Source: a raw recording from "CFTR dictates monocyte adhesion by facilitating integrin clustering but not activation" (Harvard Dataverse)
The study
The authors ask how CFTR, the channel mutated in cystic fibrosis, affects monocyte adhesion and integrins. Flow-chamber recordings were made on three days, with or without the chemokine CCL2 and with 0, 10 or 50 µM CFTR inhibitor.

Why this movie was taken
It is one field of the no-CCL2, 50 µM inhibitor condition, filmed 2022-09-08, collected to compare cell behaviour under flow between conditions. 'Rolling' names the assay, not what each cell does. The paper describes a chamber coated with P-selectin and ICAM-1. Monocyte source, inhibitor compound and timing, shear stress and time since perfusion began are not recorded. Single panel, greyscale transmitted light with DIC-like relief; nothing is fluorescent, so integrins cannot be seen. Dark bands at top and bottom appear to be channel walls. Flow is inferred to run right to left. 512 x 512 px, about 0.97 µm per pixel (inferred). 200 frames, 0.3 s apart, 0 to 59.7 s (every third raw frame; rate from the authors' sheets), no printed clock, no registration or shading correction. No addition during filming is recorded. Cell density varies between fields, and this field alone has no control beside it.

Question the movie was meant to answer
How do monocytes treated with CFTR inhibitor, without CCL2, move or stay in place on the coated surface under flow?

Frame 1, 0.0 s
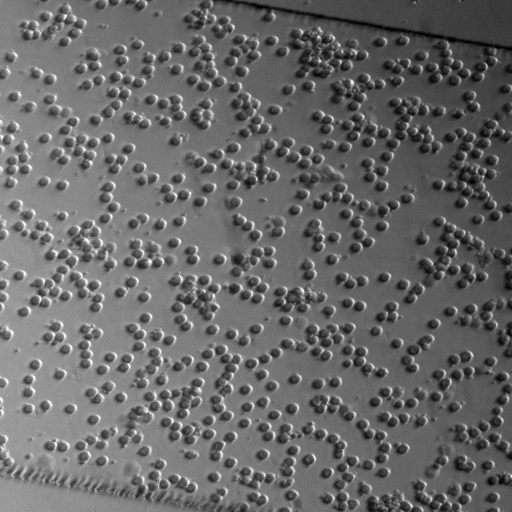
Monocytes lie on a surface that stands in for inflamed endothelium, coated with P-selectin and ICAM-1. In blood vessels, PSGL-1 on a monocyte forms brief bonds with P-selectin that break at the rear as new ones form in front, so the cell rolls slowly under shear. Chemokines such as CCL2, acting through CCR2, then switch β2 integrins (LFA-1, Mac-1) to a high-affinity state that grips ICAM-1 and stops the cell. Here CCL2 is absent and CFTR is inhibited, so the test is whether these monocytes roll, hold or wash away without that added chemokine signal. Integrin state can only be inferred from how they move.

The surface already carries several hundred cells, so much of the accumulation happened before filming. Most are round, about 11 µm across and sharply focused near the coated surface, with no obvious flattening or leading edge, so they have not visibly spread. Many sit in chains and clumps, perhaps because settled cells catch others or shelter them from flow. A few blurred cells lie out of the focal plane, probably above the layer or on top of clumps. Small granules beside some cells could be platelets or debris. One still cannot separate rolling from firm arrest, or either from simple settling; displacement over the coming seconds must do that.

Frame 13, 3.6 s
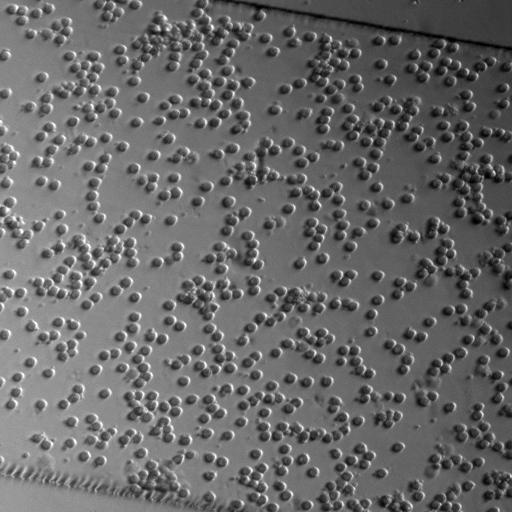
Most of these monocytes are creeping rather than firmly arrested, a speed that fits rolling on P-selectin. Against the fixed chamber walls, single cells and short chains shift downstream by a few to about 15 µm in 3.6 s, roughly 1–4 µm/s. Freely carried cells would normally travel much faster, so PSGL-1–P-selectin bonds are probably breaking and re-forming beneath them, although shear is not recorded. Some cells barely move; they may be integrin-held, or just rolling very slowly.

Clumps behave differently. A large aggregate near the upper wall travels about 140 µm, near 40 µm/s, changing shape and loosening as it goes, and a small rosette also tumbles downstream past slower cells. An aggregate projects further into the flow, so drag probably loads its few surface bonds more heavily. Other clumps stay nearly in place, so clumping alone neither shelters nor dislodges cells. The surface remains crowded, with no obvious mass detachment.

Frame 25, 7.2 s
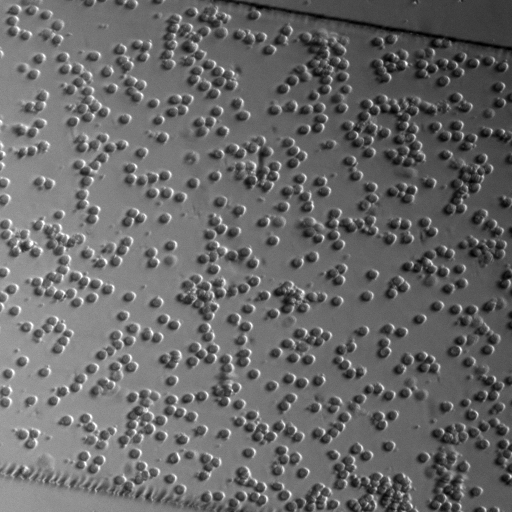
Two kinds of transport continue, and the gap between them has widened. Most single monocytes and chains keep creeping at about 1–3 µm/s without detaching en masse, as expected for rolling on P-selectin that has not yet led to firm arrest; contact drag alone is not excluded. Several compact clumps in mid-chamber stay while neighbours slide past, so some cells are anchored, perhaps by integrin–ICAM-1 or a surface irregularity. That anchorage is not rigid: several monocytes stream past the upstream mid-chamber clump at 5.7–6.0 s, and by 6.6 s its granular core has rounded up, having shifted roughly 5 µm downstream over the interval.

Aggregates behave differently. The one beside the lower wall breaks away at roughly 100 µm/s, blurs, then sharpens as it slows to about 40–50 µm/s and leaves the field. It probably lifted partly off the coating, then regained brief, weak contact. The upper-wall aggregate is also swept out, well above its earlier 40 µm/s average, and another arrives from upstream over slower cells. These bursts suggest few or no working bonds, so aggregate speed should not be read as monocyte rolling speed.

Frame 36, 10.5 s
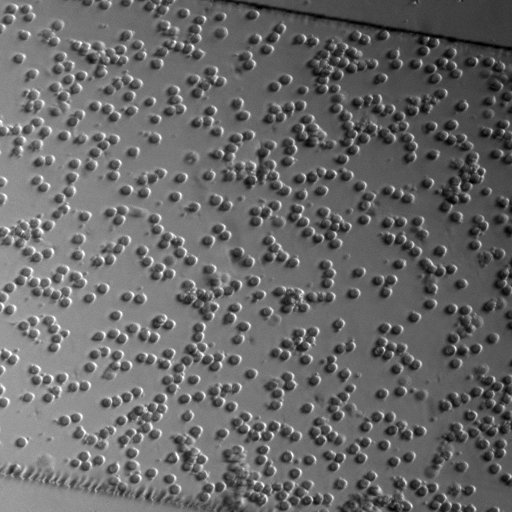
Anchored clumps are now acting as obstacles that halt creeping monocytes. Two mid-chamber clumps keep their cores in place, although a few cells land on the edge of the downstream one at about 8.7–9.3 s and slip off again by 9.9 s, so its rim is looser than its core. On the upstream side of the other, a single cell creeps across a short gap, touches the tail at about 7.8 s and stays there, lengthening a row of three. Just beyond, another loose cluster tightens as its upstream cells close on downstream members that barely move. So some stopping comes from contact with held neighbours, and stopping alone does not show integrin activation; cell–cell adhesion or simple blocking would look the same.

Unobstructed single cells still creep at about 1–4 µm/s, remain round and do not detach en masse. Rolling on P-selectin without widespread arrest remains the likely reading.

Aggregates still break loose. A large one beside the lower wall moves slowly at first, then covers roughly 90 µm between 9.3 and 10.5 s (about 75 µm/s) and partly blurs, probably because its few bonds gave way under drag.

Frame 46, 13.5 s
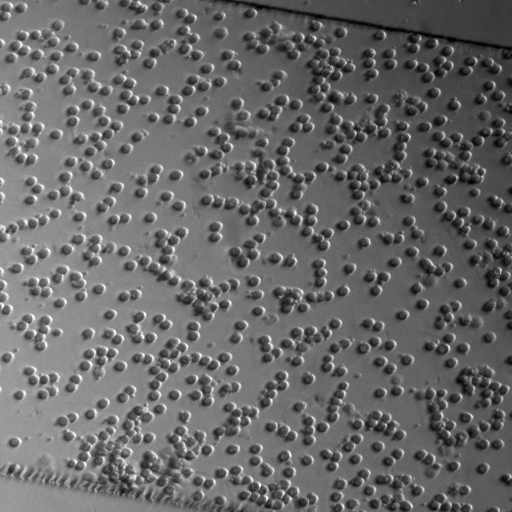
The monocyte aggregates are now colliding, and adhesion between cells is outlasting some of their grip on the coating. Beside the lower wall, the breakaway aggregate overtakes a slower clump by about 11.4 s. The joined mass loosens and travels more slowly than in its earlier burst, and a second aggregate closes in from upstream at tens of µm/s. Slow cells probably add drag and surface bonds to the moving mass; friction near the wall could contribute.

The downstream mid-chamber clump keeps its core in place even when a small blurred group reaches it at 10.5 s and packs onto its flank by about 11.1 s, so its attachment withstands repeated contact and added cells. At its neighbour, a further creeping cell nears the waiting row.

Most unobstructed monocytes still roll or creep at about 1–3 µm/s, but about one cell in five, isolated cells included, shifts less than 1 µm in 3 s. Nothing blocks the isolated ones, so their own attachment must hold them, perhaps integrin–ICAM-1 or dense P-selectin bonds; neutrophils can hold firmly on P-selectin alone, without chemokine [PMC5291781]. The held monocytes remain round, without visible spreading.

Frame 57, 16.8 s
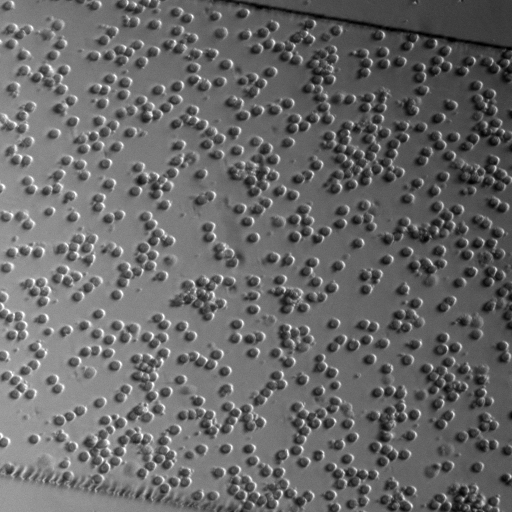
The cohesion of the aggregates proves limited: the second aggregate reaches the joined mass beside the lower wall by 13.8 s, the whole pile blurs into a streak at about 14.1 s, and by 14.4 s it has gone, probably swept out, leaving separate, sharply focused monocytes beneath. Those cells kept enough hold on the coating to be left behind, which tempers my earlier emphasis on cell–cell adhesion outlasting surface grip. A smaller ring of cells arriving behind it slows and loosens there by 14.7 s, and others spread too, including a ring-shaped one further upstream. Spreading probably puts more cells against P-selectin and fewer up in faster flow, so lost aggregates and newly held cells can come from the same clump.

In mid-chamber, the firmly held clump still does not move, although a chain trailing on its downstream side separates and creeps away. Upstream, monocytes have packed into a broad patch.

Unobstructed single cells still mostly creep at about 0.5–2.5 µm/s, with roughly a fifth nearly stationary and none visibly spread: rolling-like motion persists without general arrest.

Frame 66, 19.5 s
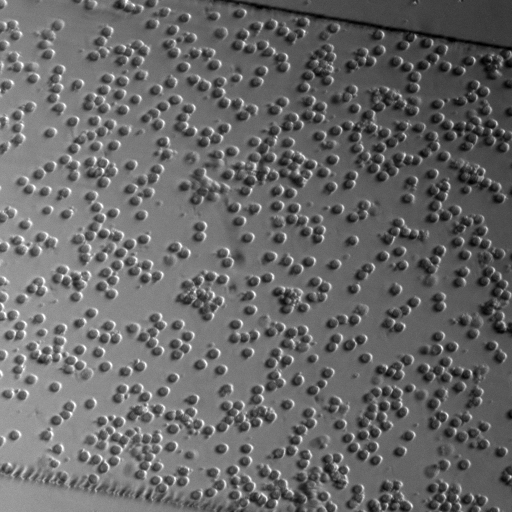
The aggregates are cycling between slipping and re-catching, and each re-catch lays monocytes flatter on the coating. A compact clump downstream of the held mid-chamber cluster creeps until about 17.7 s, then bursts to about 120 µm/s and blurs by 18.0 s. It slows to roughly 20–30 µm/s by 19.2 s, sharpens and opens into a low row. Probably its few loaded bonds failed together, then more cells formed fresh P-selectin contacts as it unrolled. A larger upstream group blurs at 18.6 s; what is probably the same group is back in focus by 18.9 s and about 125 µm downstream by 19.2 s, averaging some 200 µm/s. It slows to about 40 µm/s and loosens, but is partly blurred again by 19.5 s.

The packed upstream patch and a cross-stream chain also loosen, so these assemblies are transient. The anchored clump keeps its core but sheds single monocytes: one edges out from its downstream side, separates by 17.7 s and blurs away at 18.0 s, and another leaves at about 18.9 s. Cells at the rim are therefore held less firmly than the core.

Most unobstructed single cells still creep at about 1–3 µm/s, round, with roughly a fifth stationary: no shift toward general arrest.

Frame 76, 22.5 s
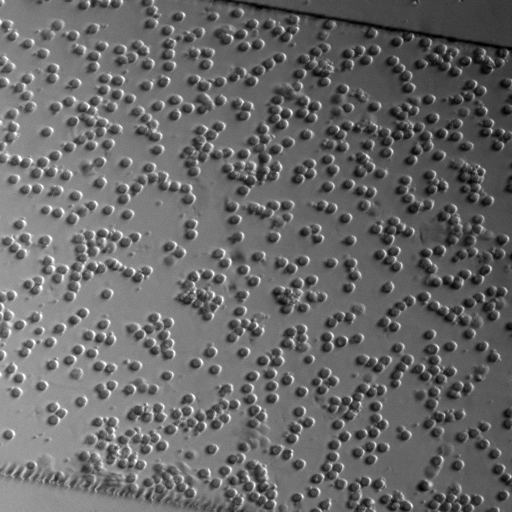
The monocyte aggregates again land, unroll and partly slip. On the downstream side of the field, one compact clump bursts to about 70 µm/s just after 20.1 s, slows to about 15 µm/s by 21.0 s among creeping cells and begins to open. Its leading cells blur and slip at 21.9–22.2 s, leaving a low row of sharply focused cells by 22.5 s. Probably each cell that reaches the coating adds P-selectin bonds and lowers the drag per bond, while cells still riding on others are lost. Beside the lower wall, an aggregate jumps tens of µm and brakes, and loosened groups now lie there beside streaks of fast cells, so bond failure continues alongside recapture.

Held cells keep gathering others. In one loose group below mid-chamber, the downstream cells shift less than about 1 µm while upstream members close in by 8–10 µm, packing the group. The two compact mid-chamber clumps remain in place.

Unobstructed single cells still creep at about 1–4 µm/s, round and unspread, giving no sign of spreading integrin-mediated arrest, although integrin state itself remains unseen.

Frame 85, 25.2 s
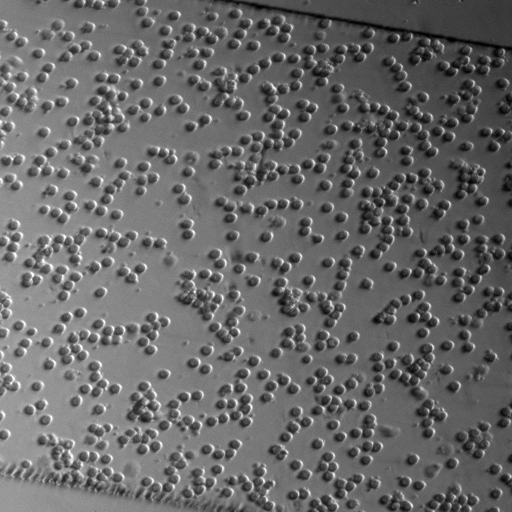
The monocyte aggregates keep failing and re-catching, and cells already slow on the coating now help stop them. Toward the lower wall, monocytes pack into a patch, part of which blurs at 24.6 s; about 40 µm downstream (roughly 70 µm/s), a sharp, compact clump appears at 25.2 s on a small group that had barely moved. Cell–cell adhesion or simple blocking could explain that capture. Further upstream, another aggregate averages about 40 µm/s, nearly stops from 24.0 s and opens into a sheet.

The loose group I called held is only partly so: its downstream cells now string out and creep away. The two mid-chamber clumps remain fixed. These, and several other stationary clumps near the upper wall and upstream, contain granular bodies smaller than monocytes, perhaps platelets or debris, so anchoring may not come from monocyte integrins alone.

Most unobstructed single cells still creep at about 1–3 µm/s, round, with a few stationary.

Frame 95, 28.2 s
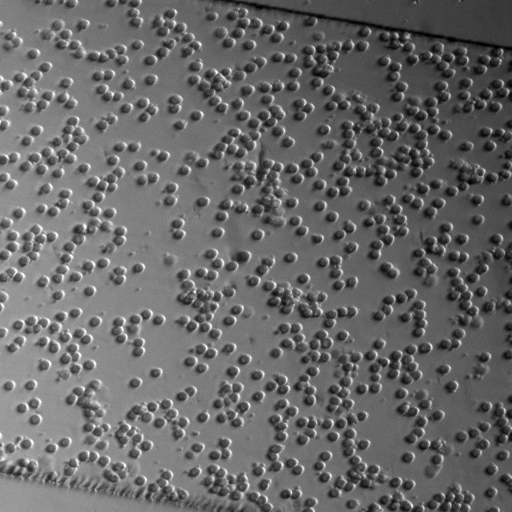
Unrolling onto the coating lets the monocyte aggregates re-catch, but that grip soon fails in places. The compact clump captured near the lower wall opens into a row by 26.7 s, slowing from about 20 to 10 µm/s as more cells probably gain P-selectin contacts. The row then splits: upstream cells stay behind in focus, while the leading part piles up and blurs by 28.2 s, probably lifting as cells overtake slowed neighbours.

Near the upper wall, another aggregate sweeps out at 50–60 µm/s. Upstream, an arriving aggregate slows from about 27.3 s and opens into a broad net among slow cells, so contact with them may help brake it.

The mid-chamber clumps hold. A granular body upstream also stays put while some monocytes beside it move on, strengthening the idea that non-monocyte material anchors some clumps.

Most single cells still creep at about 2–4 µm/s, round, with a few unobstructed ones stationary; general arrest has not developed.

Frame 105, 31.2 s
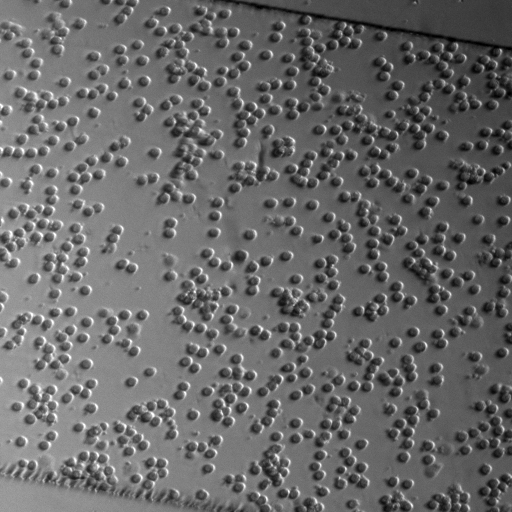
The monocyte aggregates are now splitting as well as sliding, because cells within one clump lose and regain the coating at different times. The net upstream of mid-chamber packs together by 28.8 s, moves at about 30–50 µm/s and thickens. By 30.3 s its leading part blurs into a streak, probably cells torn into faster flow, while a compact rosette stays behind and slows from about 60 to 4 µm/s. The rosette must hold enough bonds to outlast the link to its neighbours. Toward the lower wall, a blurred pile slows to about 10 µm/s and opens into sharp, separate cells.

Another clump slides off a fixed linear mark, perhaps a scratch or fibre, leaving a small group anchored there. A stationary granular body is also uncovered. Surface features or foreign material therefore remain plausible anchors besides integrins, without retaining every cell they meet.

The mid-chamber clumps hold. Most unobstructed monocytes still creep at 1–3 µm/s, round and unspread.

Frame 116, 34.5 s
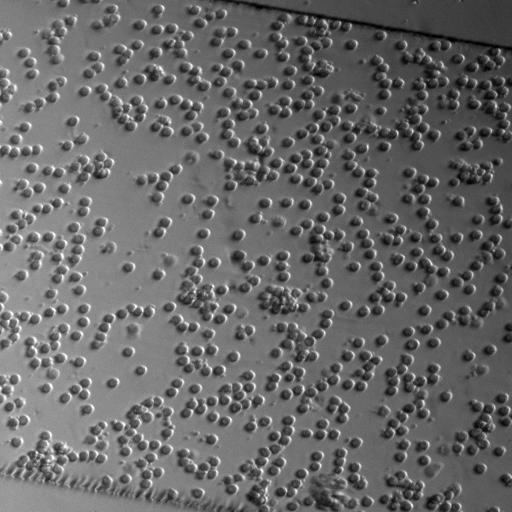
The anchored mid-chamber clumps still hold against flow, but one is now yielding under added load. A rosette rolls in from upstream at about 20 µm/s, speeds up and blurs, then meets the held clump by 33.0 s. Its cells drape around the upstream side and pack in by 34.5 s, so cell–cell adhesion or blocking stops it. That clump has reshaped, its downstream edge shifting about 10 µm, so calling it fixed now overstates its grip; extra drag probably broke or moved some attachments. Its neighbour stays put.

The rosette left behind last time slips onto the linear mark, loosens and slows almost to a stop there, strengthening the case for surface features as anchors. Upstream, another aggregate brakes from about 80 to 20 µm/s among slow cells, while one near the lower wall streaks away.

Unobstructed single monocytes still mostly creep at about 0.5–3 µm/s, round and unspread, without general arrest.

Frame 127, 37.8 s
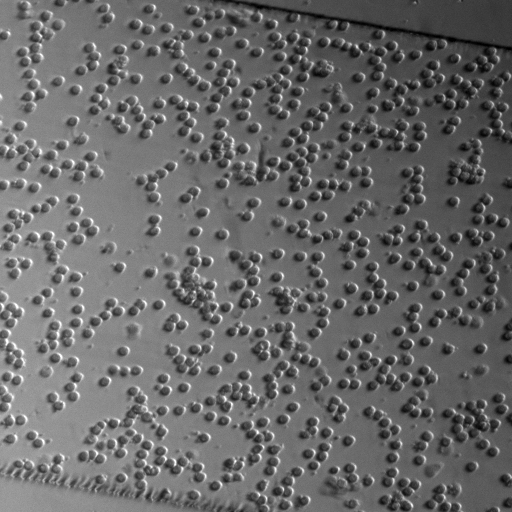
One of the long-held mid-chamber clumps now sheds monocytes while its core stays put, so its anchorage belongs to a subset of cells or material beneath. The clump loaded at 33–34.5 s stretches downstream by 36.0 s; by 36.6 s a small rosette has separated, slowing from about 9 to 4 µm/s as it probably gains P-selectin contacts. Other cells cross the gap, some probably from the same clump, and pack into the downstream held clump by 37.2 s. Shed load can thus be recaptured by the next anchored group without integrin activation.

The linear mark also holds only briefly: the rosette that had nearly stopped there slides about 35 µm downstream, mostly by 36.6 s, then nearly stops again on plain coating, weakening my case for the mark as its anchor. Along the lower wall, a blurred mass streaks past at 35.7 s and the downstream clump there is lost, leaving scattered sharp cells.

Most unobstructed monocytes still creep at about 1–3 µm/s, round and unspread, with a few stationary.

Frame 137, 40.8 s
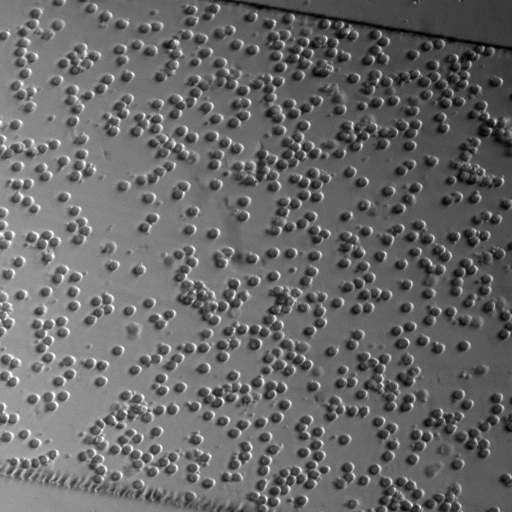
The downstream mid-chamber clump keeps its anchored core but quickly loses the monocytes it had just caught, so its recapture in the last note was brief. Its cells string out downstream by 38.7 s; by 39.3 s a separate group lies about 50 µm beyond, and it blurs at 39.9 s. What is probably the same group is back in focus at 40.2 s, more than 90 µm from its place at 39.6 s and packed among slow cells, before leaving the field by 40.8 s. Links among those cells and the clump, or their P-selectin bonds, probably failed under the added drag, while the more firmly attached cells or material stayed. The upstream anchored clump holds.

The rosette that had nearly stopped on plain coating also slips, apparently opening into a low row about 45 µm downstream; its pause was transient slowing, not stable arrest. New monocytes now gather over the linear mark. Near the downstream end, another rosette slows among creeping cells and packs with them, again pointing to contact as a brake.

Unobstructed single monocytes mostly creep at about 0.5–2.5 µm/s, round and unspread; roughly a fifth, isolated cells included, remain stationary.

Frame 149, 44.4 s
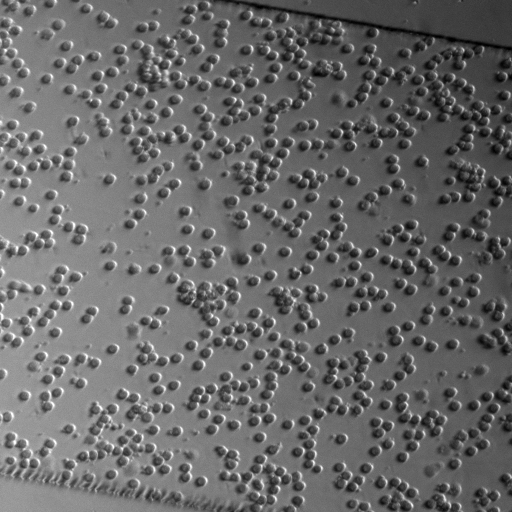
The linear mark now works as a trap again: monocytes already over it stay, and a loose upstream group closes in by about 42.0 s and packs against them through 44.4 s, with some rearrangement. Granular material in that cluster, the surface feature or neighbour contact could be anchoring it, so the rosette's earlier escape does not rule the site out. Downstream mid-chamber, the held clump also gathers creeping cells, while its upstream neighbour stays put.

Foreign material is not always fixed. A small granular body near the upper wall holds until 42.6 s, just as a fast, blurred aggregate sweeps past it; by 43.5 s the body lies roughly 20 µm downstream, at the end of a chain of monocytes, where it lodges again. Passing cells, or the creeping chain, probably pulled it loose. A larger granular body close by does not move, so such material differs in its own grip. The aggregate is back in focus by 43.8 s and brakes to about 20–25 µm/s among slow cells, as in earlier re-catches.

Unobstructed single monocytes still creep at about 1–4 µm/s, round and unspread. Some isolated cells near the downstream end remain stationary, so firm holding is present but not spreading.

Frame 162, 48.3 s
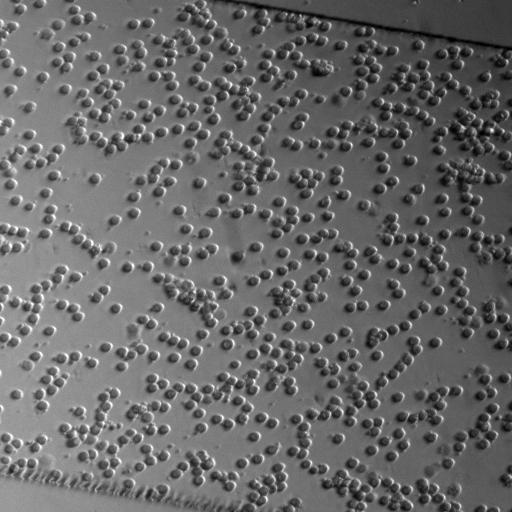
The anchored mid-chamber clumps are separating again into a persistent core and exchangeable monocytes. The downstream clump thickens as cells press onto it until about 46.2 s. By 47.1 s it has thinned into an oblique band, and its leading cells string out about 20 µm downstream while its granular lower part stays put. Added drag probably broke the weaker cell–cell or P-selectin links first. Its upstream neighbour holds, and cells that blur past at 47.7 s probably settle, back in focus, beside it by 48.3 s.

Other aggregates keep slipping and re-catching. One near the upper wall leaves at about 40 µm/s, while a group below it slides about 30 µm and opens into a row. Beside the lower wall, an arriving mass spreads among slow cells.

Most unobstructed single monocytes creep at about 0.5–3.5 µm/s. A few barely move, yet remain round, so selective firm holding without visible spreading persists; integrin involvement is still inferred.

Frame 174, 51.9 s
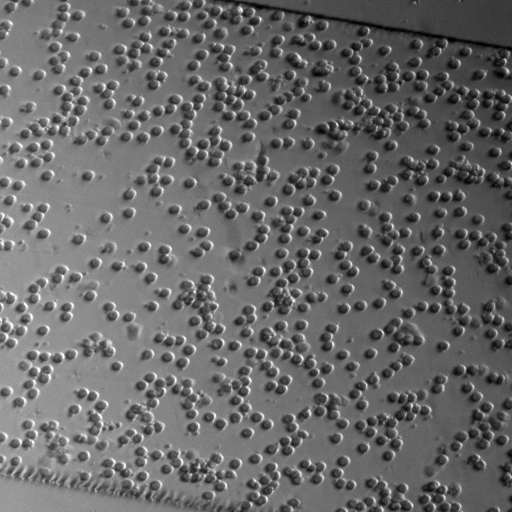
The downstream mid-chamber clump turns over its monocytes while its granular core stays put. The leading cells strung out in the last note break away as a small group by 48.6 s, pause just downstream, blur at 49.5 s and are gone by 49.8 s, leaving a compact clump. By 51.9 s, creeping cells from upstream have packed onto its rear, so weakly linked cells are lost and replaced around a stronger attachment. Its upstream neighbour also holds. Over the linear mark, a chain slides away downstream while a smaller core stays.

Below these clumps, a group bursts free at roughly 60 µm/s and blurs at 49.5 s, then slows and opens among slow cells by 50.7 s, probably forming new P-selectin contacts. It appears to slip again by 51.9 s, so landing is not arrest. Another arriving aggregate brakes from about 50 to 10–20 µm/s on meeting creeping cells.

Most unobstructed single monocytes still creep at about 1–3 µm/s. Some isolated cells barely move, yet stay round: selective holding without visible spreading or general arrest.

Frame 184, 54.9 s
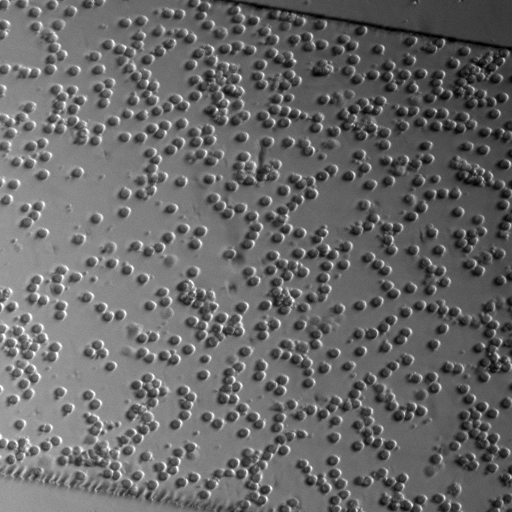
The downstream mid-chamber clump again replaces its lost monocytes by stopping slower aggregates. A rosette approaches along the coating at about 10–15 µm/s, and by 54.3–54.9 s its cells press onto the clump's upstream tail while the granular core stays put. That fits capture by a neighbour, through cell–cell adhesion or blocking, rather than integrin arrest. The upstream held clump also stays, as does a small cluster over the linear mark.

A larger aggregate brakes from about 50 to under 20 µm/s among creeping cells, then blurs and speeds up by 54.9 s, probably because the bonds it regained failed again under drag. Beside the lower wall, a clump travels about 95 µm downstream and opens into a low row as it slows.

Most unobstructed single monocytes still creep at about 1–3.5 µm/s, round and unspread. About one cell in five, and a similar share of isolated cells, shifts less than about 1 µm in 3 s. That share has not risen since filming began, so firm holding remains confined to a minority, by bonds this movie cannot identify.

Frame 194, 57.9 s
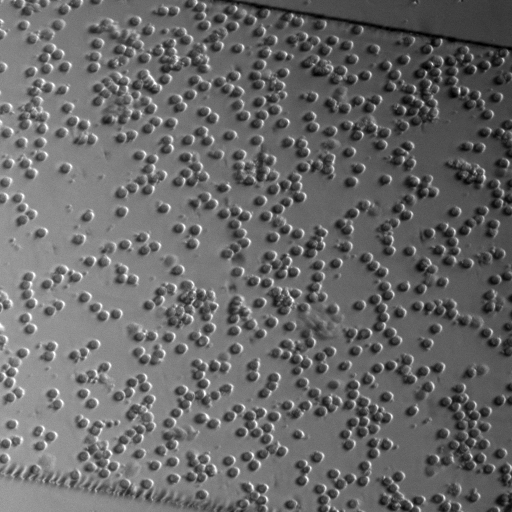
The monocyte aggregates still re-catch without arresting, and landing among slow cells remains their main brake. The aggregate that blurred at 54.9 s is back in focus by 55.2 s, blurs again at 55.5 s, and by 55.8–56.1 s meets creeping cells beside the upstream held clump. It slows to about 10–20 µm/s and opens, probably through new P-selectin contacts, but has bunched up and partly blurred again by 57.9 s. Behind it, a compact clump arrives at roughly 60–80 µm/s and smears out as it nears the same area. The lower-wall row appears to slip out of the field at about 40–60 µm/s.

At the downstream held clump, the newly caught cells swing around its flank and pack beneath it while the granular core stays put, so their attachment is looser than the core's.

Most unobstructed monocytes creep at about 0.5–4 µm/s, while about a fifth of all cells, including isolated ones, move 1 µm or less in 3 s and are still round. Nearly a minute therefore shows persistent rolling-like motion with minority holding. Without a control, this cannot be credited to CFTR inhibition.

